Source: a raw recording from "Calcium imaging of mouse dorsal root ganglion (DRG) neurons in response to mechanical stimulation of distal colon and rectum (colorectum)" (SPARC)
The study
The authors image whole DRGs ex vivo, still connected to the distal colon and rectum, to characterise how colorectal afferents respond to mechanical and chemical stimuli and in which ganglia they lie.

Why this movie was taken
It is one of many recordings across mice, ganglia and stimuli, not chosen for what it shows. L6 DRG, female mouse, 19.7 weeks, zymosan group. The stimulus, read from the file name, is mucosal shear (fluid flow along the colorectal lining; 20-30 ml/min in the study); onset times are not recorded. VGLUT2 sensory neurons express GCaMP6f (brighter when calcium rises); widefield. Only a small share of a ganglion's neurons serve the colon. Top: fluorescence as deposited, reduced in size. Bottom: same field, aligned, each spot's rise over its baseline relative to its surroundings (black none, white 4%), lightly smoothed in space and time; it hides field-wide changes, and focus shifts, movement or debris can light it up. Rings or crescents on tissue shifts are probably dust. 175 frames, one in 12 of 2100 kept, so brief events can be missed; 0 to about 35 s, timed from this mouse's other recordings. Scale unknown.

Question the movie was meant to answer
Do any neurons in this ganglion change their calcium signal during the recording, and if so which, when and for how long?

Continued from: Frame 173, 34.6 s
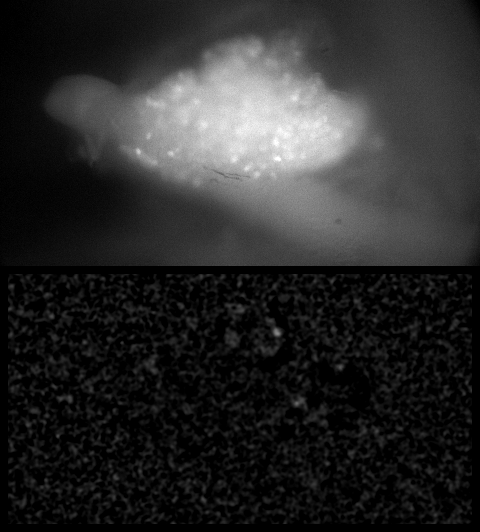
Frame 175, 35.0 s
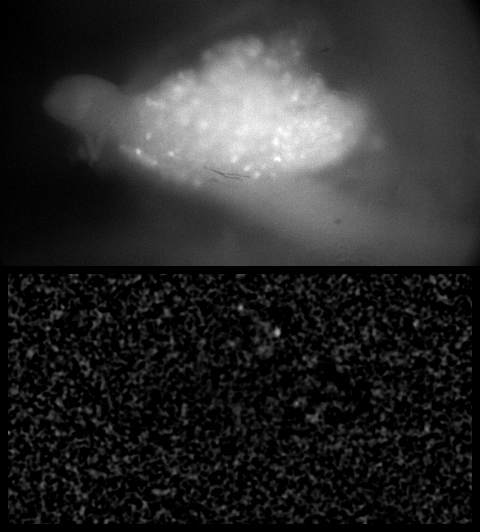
The ganglion ends mostly quiet, with one upper-lobe neuron active again. Its calcium signal is still climbing at 35.0 s, about 2 s after it emerged, and stands roughly 3-5% above baseline in a compact spot where the neuron recruited at the 8.1 s jolt lies. Other somata keep their contrast, so one cell firing a slow train of spikes is the likeliest reading. The recording stops before any recovery, so the bout's duration is unknown. Because the ganglion had already slipped back by about 31 s, this firing probably comes after flow ended, as an after-response or as spontaneous activity.

A tiny spot higher in the lobe stands out only in the last frame, when grain also rises outside the tissue, probably because smoothing has fewer frames to average at the end. I would not count it as a response. The stump-end neuron stays at baseline, which supports its bout having ended, and the row neuron has been silent since about 21 s.

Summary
This L6 ganglion packs together sensory neuron somata, only some of which serve the colorectum. Spikes arriving from their endings open calcium channels in the soma and brighten GCaMP6f; pumps and mitochondria then restore the baseline. Most somata stayed quiet, while a few fired in separate bouts. At about 8.1 s the whole ganglion jolted and brightened by about 1%, probably because flow began, and it slipped back at about 30-31 s. An upper-lobe neuron, weakly raised from 6.2 s, jumped at 8.2-8.6 s, peaked at 13% above baseline near 9.7 s and adapted over about 8 s; one other soma, and perhaps a hazier one, rose with it. A row neuron nearer the tapering end fired about ten bouts from 2 to 20 s, beginning before the jolt, then fell silent. A tapering-end neuron was active at 0-2.5 s and again at 12-16 s. An upper-lobe neighbour fired from about 17 to 24 s, a stump-end neuron near 17, 20, 23, 25 and 29-33 s, and a central neuron weakly from about 12 to 28 s. Other somata kept their contrast and sharpness, so focus changes explain few of these events.

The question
Yes, with limits. At least six neurons changed their calcium signal, for about one to several seconds per bout: the upper-lobe cell (8.2 to about 18 s, and again from 33 s; see 9.3 s), its neighbour (17-24 s), the row cell (2-20 s; see 7.6 and 16.5 s), the tapering-end cell (0-2.5 and 12-16 s; see 13.3 s), the stump-end cell (strongest at 19-21 and 29-33 s) and, more weakly, the central cell (see 24.3 s). Flow onset is not recorded. The jolt at 8.1 s is only an indirect sign, but similar shifts and brightening come as repeated plateaus in distension recordings of this ganglion. If it marks onset, the upper-lobe cell and the soma that rose with it are the best candidates for flow responses. The row cell was active beforehand, and the later cells cannot be separated from spontaneous firing. The movie shows no effect of zymosan, and skipped frames blur starts and peaks.

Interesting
1. The upper-lobe neuron jumps at the probable onset and adapts. In a second shear recording of this ganglion, a soma at the same place also jumps with the field's jolt and fades over about 20 s, and its signal also rises during distension. It may be a muscular-mucosal afferent, a class known in L6 that answers both stimuli (PMC6513768). Moderately sure. Test: repeat flow and distension with recorded onsets and focus-corrected imaging.

2. The row neuron fires about every 1-1.5 s before the jolt, in longer plateaus afterwards, and not at all after about 21 s. Flow might reshape ongoing firing in a sensitised afferent. Sure of the bouts, unsure of the cause. Test: long recordings without flow, then blocking conduction in the colonic nerve.

3. Two upper-lobe somata, about one and a half cell widths apart, hand over activity around 17 s. Neighbours might influence one another, perhaps through satellite glia, but independent firing is at least as likely. Low confidence. Test: count such handovers against chance in many recordings; if they exceed it, block gap junctions.

